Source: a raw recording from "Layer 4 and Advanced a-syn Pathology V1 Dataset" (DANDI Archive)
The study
Alpha-synuclein preformed fibrils, which seed Lewy-like aggregates, were injected into mouse primary visual cortex (V1). Neuronal calcium was imaged there in vivo, in layer 4 at 3-6 months after injection and, in another mouse line, at a later stage.

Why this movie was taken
It is one of many runs collected to follow V1 activity. It is a spontaneous activity run, with no stimulus stated, in live Scnn1a-Cre:GCaMP8s mouse 1004 at 6 months; whether this mouse received fibrils or was a control is not stated. Two-photon imaging of GCaMP8s, mainly in layer 4 excitatory neurons: brighter when they fire; aggregates are not labelled. Left: fluorescence, fixed contrast. Right: same field, dF/F above each pixel's 30th percentile, black 0% to white +92%; fine speckle is noise, embossed edges are tissue motion. Excerpt of raw frames 555-1154 of 3000 at 10 Hz, 4 averaged per frame: 150 frames, 0.4 s apart, 0-59.6 s of clip time. Frames rigidly aligned (up to 4 px) and smoothed; bleaching not corrected. Brief events are blurred by averaging. Scale not recorded; view may be rotated or mirrored.

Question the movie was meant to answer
What spontaneous calcium activity, if any, occurs in this V1 field, and where and when?

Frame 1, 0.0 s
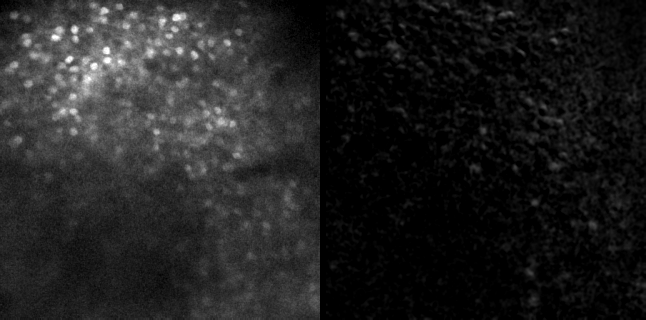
These are mostly layer 4 excitatory neurons of mouse V1, the cells that receive much of the visual thalamus's input and pass it on through local recurrent connections and up to layer 2/3. When one fires, calcium enters through voltage-gated channels and binds GCaMP8s, which brightens quickly and fades over some hundreds of milliseconds, so a 0.4 s frame reports bursts better than single spikes. With no stimulus stated, any activity should reflect ongoing thalamic and cortical drive and the animal's arousal. The run asks whether cells fire singly or together; it cannot by itself show a fibril effect, since this mouse's treatment is not stated and aggregates are unlabelled.

At the start the network is close to quiet. Many compact somata crowd one part of the field over a hazy background, probably neuropil and out-of-focus cells, while dimmer cells are scattered beyond a dark streak that may be a blood vessel's shadow. The nearly cell-free area could reflect weak expression, depth or overlying vessels, so it need not mean neuron loss. Resting brightness partly reflects expression, so the bright somata are not necessarily active. In dF/F only a few soma-sized spots rise faintly, perhaps weak or decaying transients, and the crescent edges among the crowded cells fit tissue motion.

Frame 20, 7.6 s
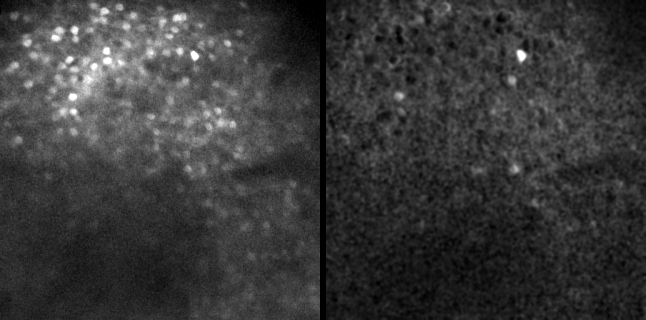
One layer 4 neuron dominates this interval, and it is probably firing in a prolonged train or repeated bursts. Its soma lights up by 1.2 s and is still bright at 7.6 s. GCaMP8s fades much faster than that after a single burst, so calcium must keep entering or be cleared unusually slowly. Whether this is ordinary spontaneous drive or abnormal excitability cannot be told from one cell.

Other cells join weakly and at different times. A pair beyond the dark streak rises at 1.2 s and fades, a close neighbour of the dominant cell brightens from about 4 s, and by 7.6 s one soma in the crowd and another near the streak are up. This looks sparse and staggered rather than synchronous.

The haze also rises across the field at 7.6 s, by about a fifth in the crowd. The crowded somata look dark only because they gain a smaller fraction: nearly all of them brighten too and keep their contrast, so the tissue has not simply slipped out of focus. Shared neuropil activity, perhaps with arousal, is the likelier source; in layer 2/3 of mouse V1, neuropil signals are coherent over at least 200 µm [PMC5519560]. It is not synchronous burst firing of the somata.

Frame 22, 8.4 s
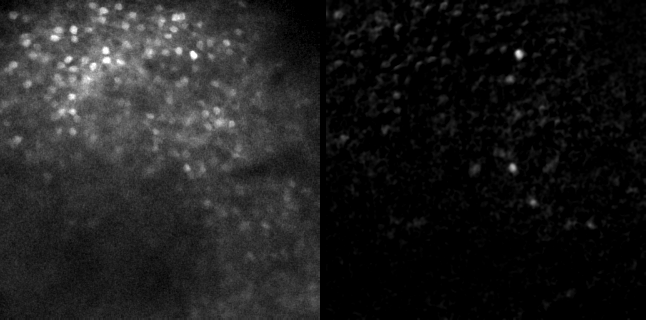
A small group of neurons beside and beyond the dark streak becomes active nearly together. The soma near the streak, already up at 7.6 s, strengthens by 8.0 s as another just beyond it lights up and fainter spots appear farther along that side. The two clearest stay up at 8.4 s, after the haze has gone, so they are probably real calcium transients. Shared thalamic or recurrent input could recruit them together, but so few cells could also coincide by chance, and 0.4 s frames cannot give their firing order.

The haze collapses across the field by 8.4 s, even where cells are sparse. The crowd does not sharpen as it goes: its somata dim along with their surroundings and lose a little contrast. That fits fading field-wide neuropil activity better than a return to focus, though a small tissue shift cannot be excluded.

The dominant neuron and its close neighbour remain active. Their slight dimming accompanies the haze's fall, so it need not mean slower firing, while the crowd soma lit at 7.6 s has faded, consistent with a short burst.

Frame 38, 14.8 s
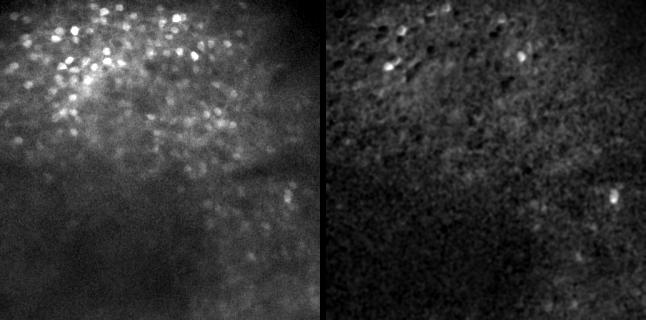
The dominant layer 4 neuron is probably firing in repeated bursts. Its calcium falls to a faint signal by 11.6 s, rebounds above its 8.4 s level by 12.4-12.8 s, declines to about half by 14.4 s and turns up again at 14.8 s. Since it can fall and be renewed within about a second, slow calcium clearance is now a less likely reason for its long activity. Its close neighbour fades after 9.6 s without sharing the rebound, so the two are not firing in lockstep.

Other cells keep their own timing. The soma beside the streak nearly fades at 9.6 s, fires again at 10.4 s and then declines. A mid-field neuron is bright at 12.8 s, half as bright at 13.6 s and gone by 14.8 s, fitting one brief burst. An elongated source beyond the streak, perhaps two touching cells, grows stronger from 12.8 to 14.8 s, suggesting accumulating spikes.

Two other crowd somata are bright at 14.8 s, but sideways tissue motion embosses their neighbours, so their signals are less certain. The haze is up too.

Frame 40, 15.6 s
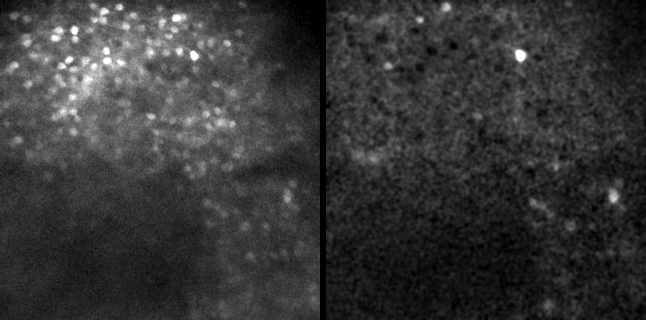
The dominant neuron fires another strong burst or train. Its soma, moderately bright at 14.8 s, climbs steeply by 15.2 s and stays intense at 15.6 s after most of the embossing has gone, so this is a real calcium transient. It is the same cell that was active from 1.2 s and rebounded at 12.8 s. A faint line reaching its soma may be a dendrite filling with calcium.

A different crowd neuron, at the field's edge, peaks at 15.2 s and is already dimming at 15.6 s, fitting a short burst. A third crowd soma, bright at 14.8 s, dims steadily; a decaying burst or the tissue settling back would both explain it.

The elongated source beyond the streak stays active, and fainter cells near it brighten by 15.6 s, perhaps through shared local input. At the crowd's margin a diffuse patch wider than a soma grows from 15.2 s, probably local neuropil or out-of-focus cells.

The haze is low at 15.2 s while the embossing persists, then rises as the embossing fades, so sideways motion does not make it. The crowd somata brighten with it and keep their contrast, which favours neuropil activity over a depth shift.

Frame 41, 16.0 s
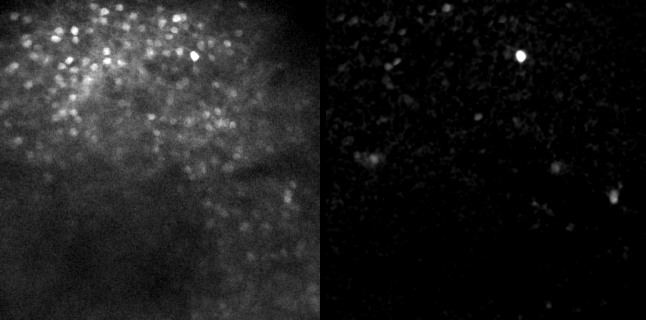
The dominant crowd neuron still holds high calcium while the field-wide haze collapses around it, so its activity is separate from whatever drives the haze. Its signal is at the top of the display range, so I cannot tell whether firing is still increasing or has only just stopped.

The haze falls everywhere within 0.4 s, even where cells are sparse. Crowd somata dim with it and lose rather than gain contrast, so this is not tissue snapping back into focus. Fading neuropil activity fits better, and GCaMP8s is fast enough to follow it.

A soma beside the streak, farther along it than the one active at 8-11 s, stays clear of its surroundings much as it has since 15.2 s, so its calcium is probably still raised. The diffuse patch at the crowd's margin resolves into a soma-sized core with a halo whose signal grows against the falling background, probably an active neuron with nearby neuropil or a second cell. The elongated source and the fainter cells beyond the streak dim, but the haze's loss could explain much of this. Activity remains sparse.

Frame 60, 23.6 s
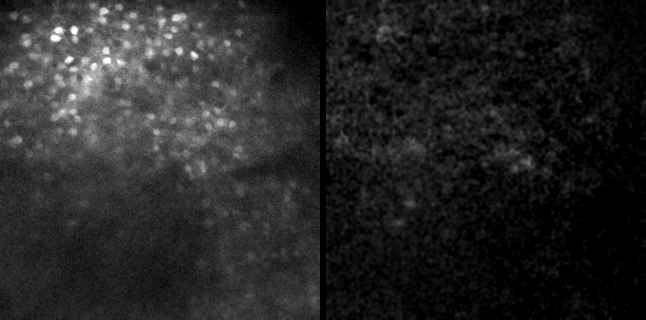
The dominant crowd neuron winds down from its third episode of firing. Its soma stays at or near the top of the display range through 18.4 s, falls to little more than half of that by 20.0 s, is weaker still at 20.8-21.2 s and is almost lost by 22.4 s. GCaMP8s usually clears faster than this, so firing probably tapered off rather than stopped at once. The soma beside the streak and the elongated source also fade to little by 20.0 s, leaving the field close to quiet.

By 23.6 s weak activity has moved elsewhere. A small cluster near the streak's inner end and a patch at the crowd's margin brighten diffusely, suggesting local neuropil with a few somata. Two faint spots also appear in the nearly cell-free area, so it probably holds some dim neurons. The raised background is now patchy: it lifts over the crowd and its margin but not in the far corner beyond the streak. Local neuropil activity makes such a pattern more readily than a shift of the whole field. I see no field-wide synchronous firing of somata.

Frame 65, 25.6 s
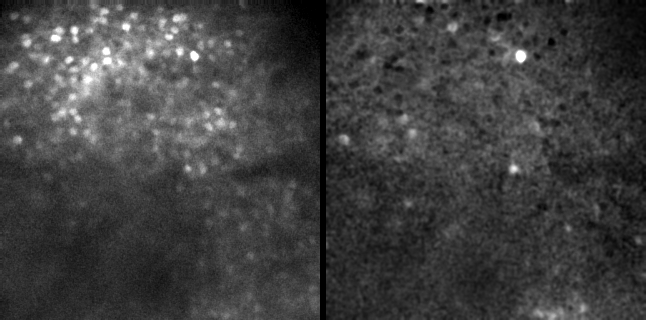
Layer 4 moves from scattered weak signals to a loose wave of firing in separate neurons. By 24.4 s one soma beside the streak's inner end is bright, with a dimmer neighbour, and another has lit at the crowd's margin. These lie near the diffuse patches of 23.6 s, so spiking somata now explain part of those signals better than neuropil alone. By 24.8 s a second margin soma joins the first; the pair then fades together, fitting brief bursts and possibly shared local input. The soma by the streak outlasts them and recovers slightly at 25.6 s.

At the crowd's edge the dominant neuron of the first 20 s returns for a fourth episode, after about three seconds of near silence: it rises modestly by 24.8 s, holds through 25.2 s, then jumps to the top of the display range by 25.6 s, suggesting a few spikes followed by a strong burst.

The haze rises broadly, to about a fifth above its usual level by 25.6 s, and a patch beyond the streak at the field's edge brightens. Crowd somata brighten as well but by a smaller fraction, so they look dark. Arousal-linked neuropil activity fits this better than a depth shift. Most somata still do not burst together.

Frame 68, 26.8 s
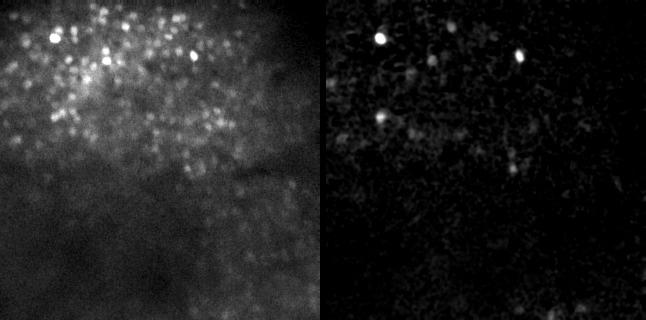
Layer 4 firing gathers about a dozen neurons by 26.4 s, staggered over roughly a second. The dominant crowd-edge neuron keeps its high calcium to 26.8 s, so its burst was strong or is continuing. A second crowd neuron reaches the top of the display range within one frame, by 26.0 s, and stays there. A thin line running from its soma at 26.0-26.4 s is probably a dendrite, where back-propagating spikes can admit calcium. Three others along the crowd's outer side flare at 26.0-26.4 s and have dimmed or gone by 26.8 s, fitting short bursts. A neuron at the crowd's margin flares by 26.4 s and still stands just as far above its surroundings at 26.8 s, so its calcium stays up. Shared drive could recruit these cells, but most of their neighbours do not join.

The haze thins first in the cell-poor area by 26.4 s, then collapses everywhere by 26.8 s. Crowd somata lose contrast as it goes, so refocusing does not explain the fall; fading neuropil activity fits better, and the tissue may even have moved slightly out of focus. The soma by the streak drops by about a third against its surroundings, so its firing has probably slackened.

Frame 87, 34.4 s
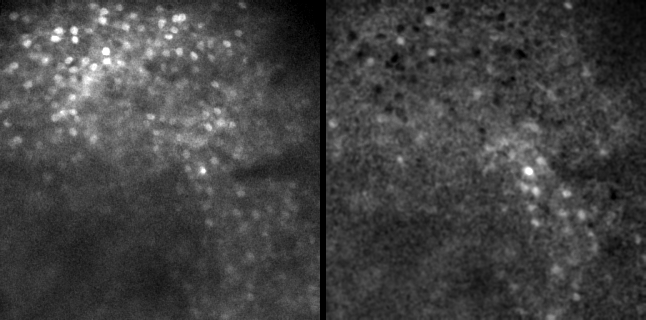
Layer 4 firing passes from one set of neurons to another, then gathers around the streak's inner end. The bright crowd and margin somata of 26.8 s dim by 28.0 s and are faint by 29.2 s even though the background has risen slightly, so their firing has really stopped or thinned out. After this near-quiet moment, three other crowd neurons are active by 30.4 s. One peaks at 32.0 s and all three fade by 34.4 s, fitting short trains.

A neuron by the streak, next to the one that was weakening earlier, rises by 30.4 s and stays bright through 34.4 s. A companion joins by 32.0 s, and both outlast the haze's fall at 33.2 s, so their calcium signals are real. By 34.4 s several somata beyond the streak and a diffuse patch beside it are up, probably local neuropil and cells sharing recurrent or thalamic input. The haze has returned and is strongest around this group and the cell-poor area. The somata still rise above their own surroundings, and crowd somata keep their contrast, so a depth shift is not needed to explain them.

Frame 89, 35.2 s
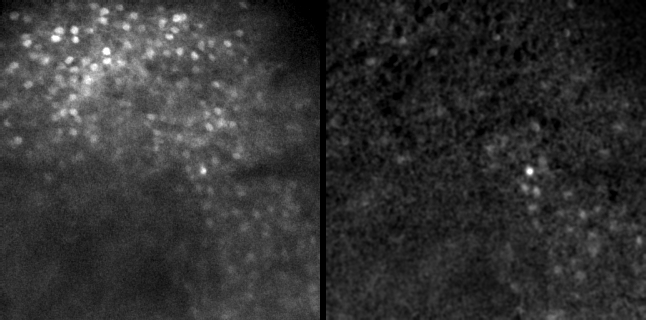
The local group at the streak's inner end keeps its calcium raised while the rest of layer 4 shows little new firing. The brightest neuron stays near the top of the display range through 35.2 s, so it is probably still firing, some five seconds after it rose. Its two close companions dim but still stand clear of the lower background, as do several weaker somata beyond the streak. That supports real activity in at least part of this group, perhaps sustained by shared recurrent or thalamic input.

The diffuse patch beside them is still distinct at 34.8 s and leaves only faint remnants at 35.2 s, fitting waning local neuropil activity, as the haze also falls across the whole field. Crowd contrast declines with the haze instead of sharpening, which again favours fading neuropil activity over a return to focus. Many crowd somata stay dark, so some tissue shift remains possible.

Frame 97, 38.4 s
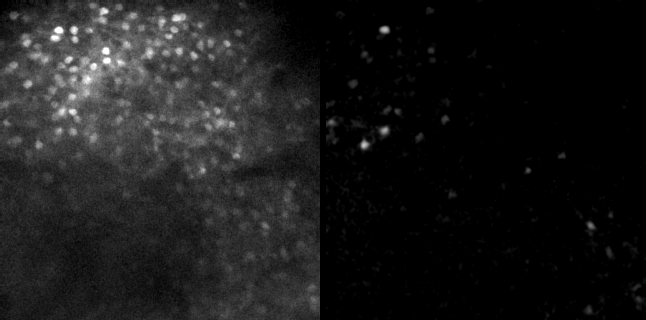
Layer 4 passes from the waning streak group to a broader burst of activity, with about ten neurons up at once from 36.8 to 37.6 s, much as at 26.4 and 32.4 s. The brightest streak neuron fades by 36.4 s. Haze then builds mainly over the crowd and in the far corner beyond the streak, while the cell-poor area hardly changes. By 36.8 s a crowd neuron and a margin neuron reach the top of the display range, a third near the margin is almost as bright, and weaker somata join. A thin process leading from the crowd neuron is probably a calcium-filled dendrite.

The patchy haze favours local neuropil activity, perhaps shared synaptic drive. Timing still differs: the third neuron fades from 37.2 s, a neuron well beyond the streak flares at 37.6 s, and a close neighbour of the margin neuron strengthens at 38.0 s.

By 38.4 s the background drops very low, most likely as neuropil quiets, leaving several somata with decaying calcium.

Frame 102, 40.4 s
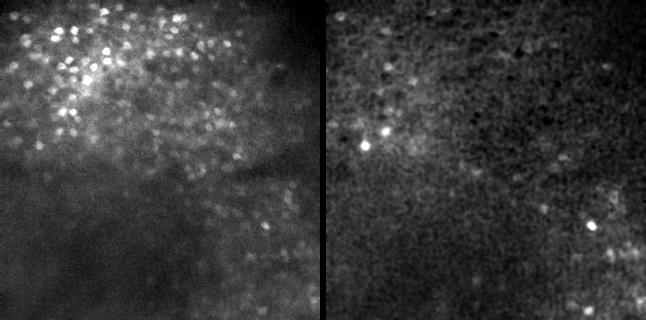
Layer 4 goes through a lull in the crowd, then renewed firing that starts beyond the streak. Calcium left in the crowd and margin somata decays to faint spots by 39.6 s, fitting the end of the previous burst. Meanwhile the neuron well beyond the streak that flared at 37.6 s, and had been decaying, brightens again by 39.2 s and is at the top of the display range at 40.0-40.4 s, so it is probably firing in a train.

Around that neuron, haze gathers in the far corner by 39.2-39.6 s while the rest of the field stays dark. A depth shift should usually act more widely, so local neuropil activity is the better reading here, and several somata there brighten by 40.0-40.4 s.

The two neighbouring margin neurons then fire again, one rising clearly at 40.0 s and the other jumping at 40.4 s as a diffuse patch appears beside them. Their repeated joint activity suggests shared input. The haze now rises field-wide, probably as neuropil activity spreads, and may add to the weaker signals.

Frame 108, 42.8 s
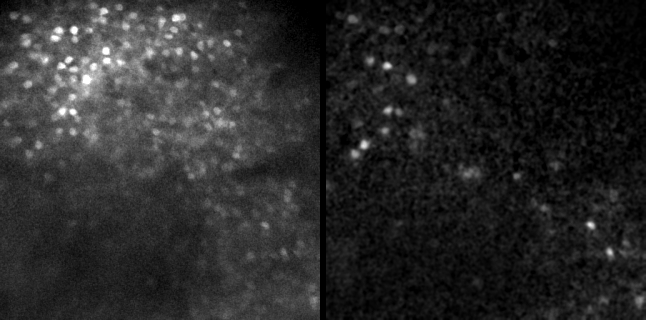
Layer 4 recruits a local group along one side of the crowd and its margin, the clearest clustered co-activity so far: about ten neurons there, and some 17 across the field, are up together near 41.6 s. The margin neuron that jumped at 40.4 s stays bright, a mid-crowd neuron flares by 40.8 s, and another farther into the crowd climbs to the top of the display range by 41.2 s. By 41.6 s close neighbours of the margin and mid-crowd neurons have joined. These cells stay bright through the low haze of 42.0 s, so neither haze nor a depth shift can explain them. They are dimming by 42.8 s, fitting firing that wanes after a second or two. Shared thalamic or recurrent input probably recruits them, although the other early margin neuron dips at 41.2 s and rebounds at 41.6 s on its own schedule and most crowd cells stay out.

Beyond the streak, the neuron in its train since 39.2 s continues, and a second nearby strengthens by 41.2 s and persists, while a third at the field's edge fades. A diffuse patch between the two groups grows from 41.6 s and outlasts the haze's fall, probably local neuropil with a few somata.

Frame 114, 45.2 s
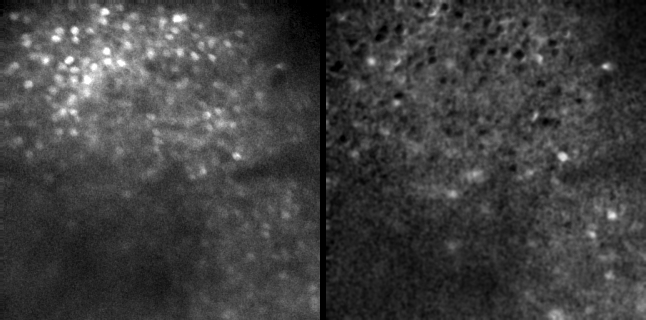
Layer 4 drops into a short lull, then firing shifts to other neurons around and beyond the streak. The crowd and margin group decays in place as the background falls very low at 43.2 s. Two neighbouring margin cells last longest, until about 44.0 s, so their trains probably ended later. The two train-firing neurons beyond the streak also fade by 44.4 s.

By 44.0 s one soma at the streak's inner end lights up with a dimmer companion, then weakens, fitting a brief burst; it is the neuron that led the group there at 30.4-35.2 s. Beyond the streak, a different neuron climbs from 44.4 s to become bright by 45.2 s, with weaker neighbours. A soma beside the streak, faint at 44.8 s, jumps to the top of the display range by 45.2 s. Local input may be recruiting different members of this region in turn.

The haze rises briefly at 44.0 s, falls, then returns more strongly with many dark crowd somata. Those somata still gain light, but less than the neuropil around them, so neuropil activity probably mixes with some tissue movement, and new weak spots at the cell-poor area's border remain uncertain.

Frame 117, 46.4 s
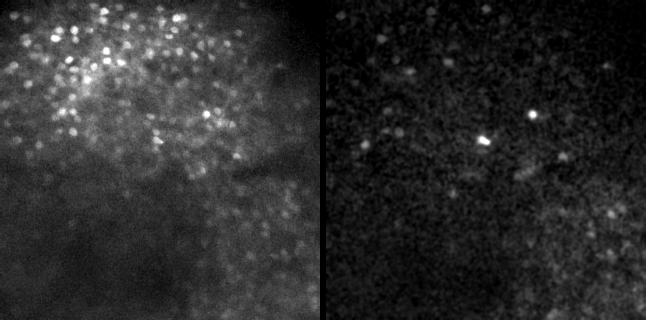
Layer 4 firing jumps to a few well-separated neurons. A neuron between the crowd and the streak reaches the top of the display range within one frame, by 45.6 s. Thin lines leading from its soma in that frame are probably dendrites filling briefly with calcium, as back-propagating spikes can cause. An elongated source nearer the cell-poor area follows just as abruptly by 46.0 s, perhaps two touching cells firing together or one soma with its proximal dendrite. Both stay intense at 46.4 s as the haze collapses, so these are strong bursts rather than a depth shift.

A crowd-margin neuron lights up by 45.6 s and is dimming by 46.4 s, while the soma beside the streak drops sharply after 45.2 s, both fitting short bursts. The fainter crowd somata may be weakly active or simply back in focus.

Beyond the streak, haze persists in the far corner after falling elsewhere, again favouring local neuropil activity there, with a few weakening somata.

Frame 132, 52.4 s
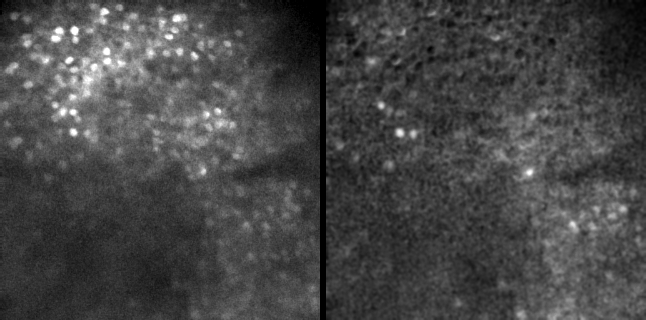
Layer 4 activity passes from the two strong bursts of 46.4 s to a small group of neighbours at the crowd's margin, which fire in overlapping sequence. Calcium in the two burst cells is already lower at 47.2 s, when the background is almost black. It then stays near half its peak through 49.6 s, and the cell between crowd and streak dips at 48.0 s and recovers, so both probably keep firing weakly. One margin neuron, weak at 47.2 s, builds to a peak near 49.6 s as two adjacent cells appear. By 51.2 s that pair is at the top of the display range while the first cell has dimmed, and all three are weaker by 52.4 s. Shared input or local recurrent excitation could recruit them, but sampling this coarse cannot show one driving another.

At 50.8 s a neuron between the crowd and the streak flashes and fades within about a second, a short burst. Beyond the streak, two close neurons are active from 49.6 to 51.2 s; one persists at 52.4 s as others nearby join. The neuron at the streak's inner end jumps up again at 52.4 s. Haze concentrates there, in the far corner and over the cell-poor area, and the crowd keeps its contrast, favouring neuropil activity over a depth shift.

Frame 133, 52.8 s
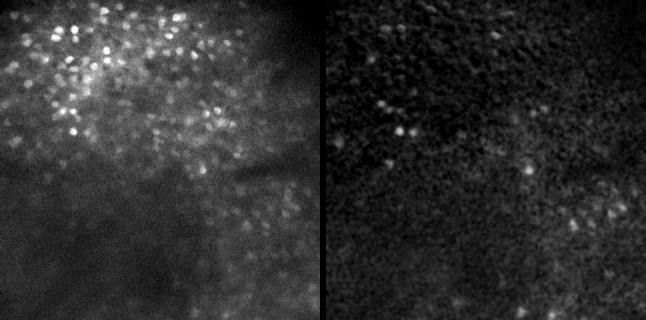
Layer 4 keeps the same few neurons active while the field-wide haze collapses within 0.4 s, so their somatic calcium is separate from whatever drives the haze. The margin pair, the neuron at the streak's inner end and the small cluster beyond the streak all stand out from the darker background. They look dimmer, but their height above their own surroundings hardly changes, so the lost haze explains most of it and their firing need not have changed.

Two neighbouring somata between the crowd and the streak become distinct. One is the neuron that burst at 45.6 s, its calcium now decaying; the other gains signal as its surroundings darken, so it is probably firing weakly.

The haze in the far corner, which outlasted the general fall at 46.4 s, now drops with the rest. Crowd somata show embossed edges, so the tissue moves slightly sideways, but they neither sharpen nor blur overall. Quieting neuropil activity is therefore the better explanation for the fall. No new strong burst appears.

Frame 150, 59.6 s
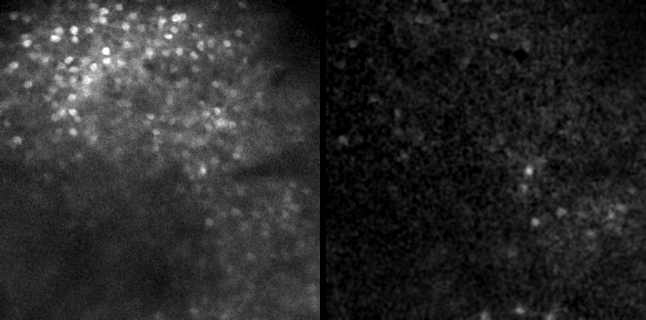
Layer 4 activity narrows to the streak's inner end, where one neuron probably fires in a long train as others nearby join. The crowd's margin pair decays to a faint remnant by 55.2 s, fitting the end of its bursts, and the cluster beyond the streak weakens. The inner-end neuron instead holds through the very dark background, strengthens from 54.8 s, stays intense from 56.0 to 58.4 s and is winding down by 59.6 s. A close companion and a neuron farther along are up by 56.0 s, persist weakly at 57.2 s after the haze collapses, and brighten again by 58.4 s. These are the same cells that were up around this neuron at 34.4 s, so a local ensemble sharing recurrent or thalamic input is plausible. The haze rises at both peaks, but the cells also rise above their own surroundings.

A crowd neuron flares by 58.4 s and is almost gone at 59.6 s, suggesting a short burst. A nearby soma that looks dark at 56.0 and 59.6 s is the neuron that dominated the first half. Its long activity inflated the baseline it is compared with, so most of the darkness is its return to rest.

Across the clip, spontaneous firing is sparse and staggered, with brief local clusters but no field-wide synchronous burst of somata.

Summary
Layer 4 excitatory neurons pass thalamic and local recurrent input through V1. When they fire, calcium entry brightens GCaMP8s, so each transient here marks a burst or train, not a counted spike.

One crowd neuron dominates the first half: it is active from 1.2 s, rebounds at 12.4-12.8 s, bursts again from 14.8 s and stays high to 18.4 s, then fires once more at 24.8-28 s before going nearly silent. Around it, other activity passes among small sets of cells. About a dozen neurons gather by 26.4 s, a group forms at the streak's inner end at 30.4-35.2 s, and about ten cells are up at 36.8-37.6 s. The largest gathering follows at 40.8-42.8 s, with some 17 cells up near 41.6 s. Separated strong bursts come at 45.6-46.4 s and a margin sequence at 49.6-52.4 s. Activity ends around the streak, with one neuron intense from 56.0 to 58.4 s.

Haze repeatedly rises by about a fifth and can collapse within 0.4 s. Crowd somata brighten with it, usually keeping their contrast, and look dark because their fractional rise is smaller. It is often patchy, so widespread neuropil activity is a better reading than loss of focus. Slight tissue movement is mixed in.

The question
The movie answers this partly. Spontaneous activity is clearly present: sparse, staggered transients in individual neurons, sometimes in local clusters. It occurs in the crowd (16.0 s), at the streak's inner end (34.4 and 59.6 s), beside and beyond the streak (45.2 s), and at the crowd's margin (40.4-42.8 and 49.6-52.4 s). The cell-poor area has few active somata, though haze rises there too. Somata never fire together across the field; 41.6 s comes nearest, and even then most stay out.

Weak signals remain uncertain because haze and small movements overlie them. Spike timing and firing order are lost at 0.4 s. A fibril effect cannot be judged without treatment and a control. In another model, nine months after fibrils were seeded in the striatum, layer 2/3 somatosensory neurons were more active than controls [PMC8643497].

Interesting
1. The neurons at the streak's inner end form a recurring group. The same four are up together around 32-35 s and again, more unevenly, at 56-58.4 s. After subtracting local background, three of them correlate with the brightest at about 0.77 on average, above all 2000 time-shifted versions of these traces. I am confident of the recurrence, less so of a wired ensemble, since shared neuropil could contribute. Test the same pairs over all 3000 frames.

2. One neuron is above its surroundings for most of the first 29 s, in at least four episodes, then almost silent for the last 30 s. Renewal within a second argues for repeated firing rather than slow clearance, and the contrast suggests a change in drive or excitability. Cell-attached recording with imaging would separate these; longer runs in fibril and control mice would show whether such cells are unusual. Its later dark look mostly reflects a baseline inflated by its own activity, though it ends somewhat below its starting level, which remains unexplained.

3. The haze may be a population signal that bursting somata mostly do not share. Two other spontaneous recordings from this dataset, one from the same mouse and one from another, show the same link: soma contrast rises with the haze. Pupil or running records would test arousal, and a calcium-insensitive red marker would exclude depth movement.

